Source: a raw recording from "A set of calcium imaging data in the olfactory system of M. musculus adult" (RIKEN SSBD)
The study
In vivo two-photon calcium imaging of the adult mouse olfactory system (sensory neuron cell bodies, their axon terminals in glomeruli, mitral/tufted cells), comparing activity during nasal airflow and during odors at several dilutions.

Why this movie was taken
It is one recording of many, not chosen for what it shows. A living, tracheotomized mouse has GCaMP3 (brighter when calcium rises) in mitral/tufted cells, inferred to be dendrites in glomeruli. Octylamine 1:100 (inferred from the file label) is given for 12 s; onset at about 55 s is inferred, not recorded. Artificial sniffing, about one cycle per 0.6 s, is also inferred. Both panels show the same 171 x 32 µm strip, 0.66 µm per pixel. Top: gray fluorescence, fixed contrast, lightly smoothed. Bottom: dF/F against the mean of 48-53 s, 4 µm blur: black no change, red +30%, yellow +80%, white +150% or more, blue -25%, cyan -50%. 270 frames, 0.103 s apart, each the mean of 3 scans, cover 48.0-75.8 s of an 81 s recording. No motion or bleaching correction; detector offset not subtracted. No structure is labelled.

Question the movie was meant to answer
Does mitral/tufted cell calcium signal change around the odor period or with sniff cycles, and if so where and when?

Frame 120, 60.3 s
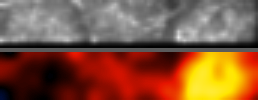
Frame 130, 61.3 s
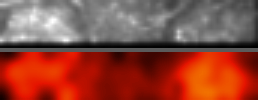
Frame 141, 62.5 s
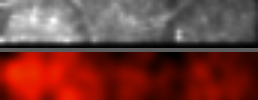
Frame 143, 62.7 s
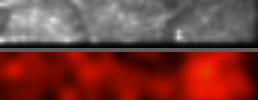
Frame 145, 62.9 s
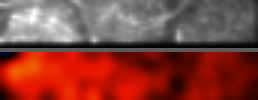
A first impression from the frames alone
The middle tuft moves half a cycle within the 0.6 s rhythm during odor and stays moved afterwards. Seen: before odor the bright and middle tufts rise together (53.5 s). Later they alternate: middle up and bright low at 64.6 and 65.2 s, then the bright recovering as the middle falls at 65.4 s and again at 73.9 s. The notes place the shift between about 58.5 and 61.5 s. Known: odors can change the sniff phase of mitral/tufted cells. Inference: a shift that outlasts presumed odor end suggests a lasting change in input or inhibition, a switch from airflow-driven to odor-driven input, or a different set of dendrites entering focus.

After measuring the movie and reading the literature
One glomerulus reverses its sniff rhythm after odor
In all four recordings opened of one spot in a mouse's olfactory bulb, one of two neighboring areas that first pulse together with the presumed artificial sniff reverses its timing three to four seconds into an odor and stays reversed for about eight seconds after the odor's presumed end, while the neighbor's weaker rhythm mostly keeps its timing.

Not testable here: airflow and odor timing, a calcium-insensitive marker, no-odor trials, input imaging, or time beyond 75.8 s. What follows concerns one field and one odor.

Seen: before odor, the bright and middle territories pulse together with a 0.6 s rhythm. In 4 of 4 trials the middle one then reverses. All 11 pre-odor cycles per trial are in the original phase, against 0 of 8 late in the odor, 0 of 11 after its presumed end and 0 of 4 in the last 2.5 s. At 1.6667 Hz its phase moves from -12 to +6 degrees to +168 to 180. Raw frame differences and half-regions give the same result.

Against the simplest version: the bright neighbor is an imperfect reference. It keeps its phase in 6-8 of 8 odor cycles and 8-11 of 11 post-odor cycles, but is weak then and drifts late in trial 6. Absolute phase depends on the assumed clock; the change relative to the neighbor does not, at about 140-185 degrees, so 'half a cycle' is approximate. The middle pattern's similarity to its own template also varies at the sniff rate, before odor as well as after, so slight focus or motion effects exist. They are unlikely to reverse all parts of one territory and not its neighbor.

The rhythm does not glide through intermediate phases. It shrinks to about 1% dF/F and regrows reversed over 2.6-4.0 s. This suggests, but does not show, that one component fades while an opposite one takes over. A large rise 11.9-12.5 s after the first response matches the 12 s exposure; the reversal continues for about 8 s afterwards while mean fluorescence is high and then falls. Each opened movie starts in phase, so the state presumably recovers between trials.

Untested: cause. Residual octylamine, sensory adaptation and lasting inhibition remain. Peripheral habituation lasting minutes, input-driven dynamics and phase-shifting inhibition are all in print. The right territory's activity has decayed by about 64 s, so it is an unlikely continuing cause.

Nearest paper opened is PMC7378796, with odor-evoked phase advance in mitral cells. The probable source, Iwata et al. 2017, has 'phase coding of odor identity' in its title but was not opened, and its link is inferred. The phase shift itself is therefore very likely the authors' own point. What may be left as new is reversal through zero and persistence past odor, in one territory; this was not found in the passages read. I score it a robust new case of a known kind, with a 20% chance that the stronger reading holds.

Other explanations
1. Residual odor in nose or tubing (octylamine may stick; inference): FOR, reversal lasts to the last frame. AGAINST, the off-rise in M and the decline of B suggest a sharp drop in odor; a low residue is not excluded. About 30%, may coexist.
2. Sensory adaptation removing the in-phase drive and exposing inhibition or late input: FOR, gradual change over 2.6-4.0 s and minutes-long peripheral habituation in print (after 30 s odor). Not separable here. About 35%.
3. Lasting change in bulb inhibition: FOR, large off-rise, reversal without rotation. AGAINST, the right territory, the visible candidate source, is active only about 57-64 s. About 25%.
4. Different dendrites entering focus, or sniff-locked axial motion: FOR, template similarity is modulated at the sniff rate and no marker exists. AGAINST, that modulation is present pre-odor too, the M pattern is similar before and after (r 0.84-0.92), all four half-ROIs reverse equally, the neighbor does not reverse, same time after onset in 4/4. About 5%.
5. Clock change, crosstalk or analysis: AGAINST, M-minus-B change survives other assumed clocks and raw frame differences; post-odor M exceeds B, so M is not a negative copy of B. Below 2%.
6. Mitral and tufted subsets exchanging dominance: fits, but pixels do not separate them; a possible implementation of the best reading.

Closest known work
Nearest opened: PMC7378796 (passages): mitral cells phase-advance to odor, tufted cells change rate, sniff-locked calcium signals. Left over here: a near half-cycle reversal through zero amplitude in one territory, outlasting presumed odor end; not found in the passages read.
Not opened: Iwata et al. 2017 (no PMC id), probable source; same phase-shift claim by title; persistence unknown. PMC3767558 (from memory, odor afterimage) was unavailable.
Other passages opened: PMC5179112, periglomerular inhibition phase-shifts mitral activity, simulation. PMC8059884, feedforward glutamate drive can explain changing or suppressed responses; no reversal in passages read. PMC6597857, inhalation-linked suppression, including clean air. PMC4585128, minutes-long peripheral habituation after 30 s odor; amplitude, not phase. PMC13116878, airflow-responsive glomeruli as reported by Iwata. PMC3610170 and PMC6397952, offset or concentration-change responses; no reversal in passages read.

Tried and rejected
Rejected: saturation, repeated frames, crosstalk, clock change, high-pass filter or gamma artefact; a smooth phase glide; spatially separate in-phase and reversed pixels within M; right-territory activity as continuing cause; any return of phase before 75.8 s (0/4 last cycles in each trial). Not rejected: small sniff-locked axial motion. 
Excerpting and averaging: each frame is 3 scans, about 5.8 frames per cycle, so 0.6 s is resolved. Signals above 4.8 Hz (for instance heartbeat) could alias, but would be damped by averaging and would not be expected to match the same 1.67 Hz in four trials or reverse one territory only (inference; raw scans not available). The excerpt hides 0-48 s and 75.8-81 s, so recovery is not seen directly; it is implied because every opened movie starts in phase. Display normalization cannot cause it: the gray panel has fixed contrast. One script failed and was redone.

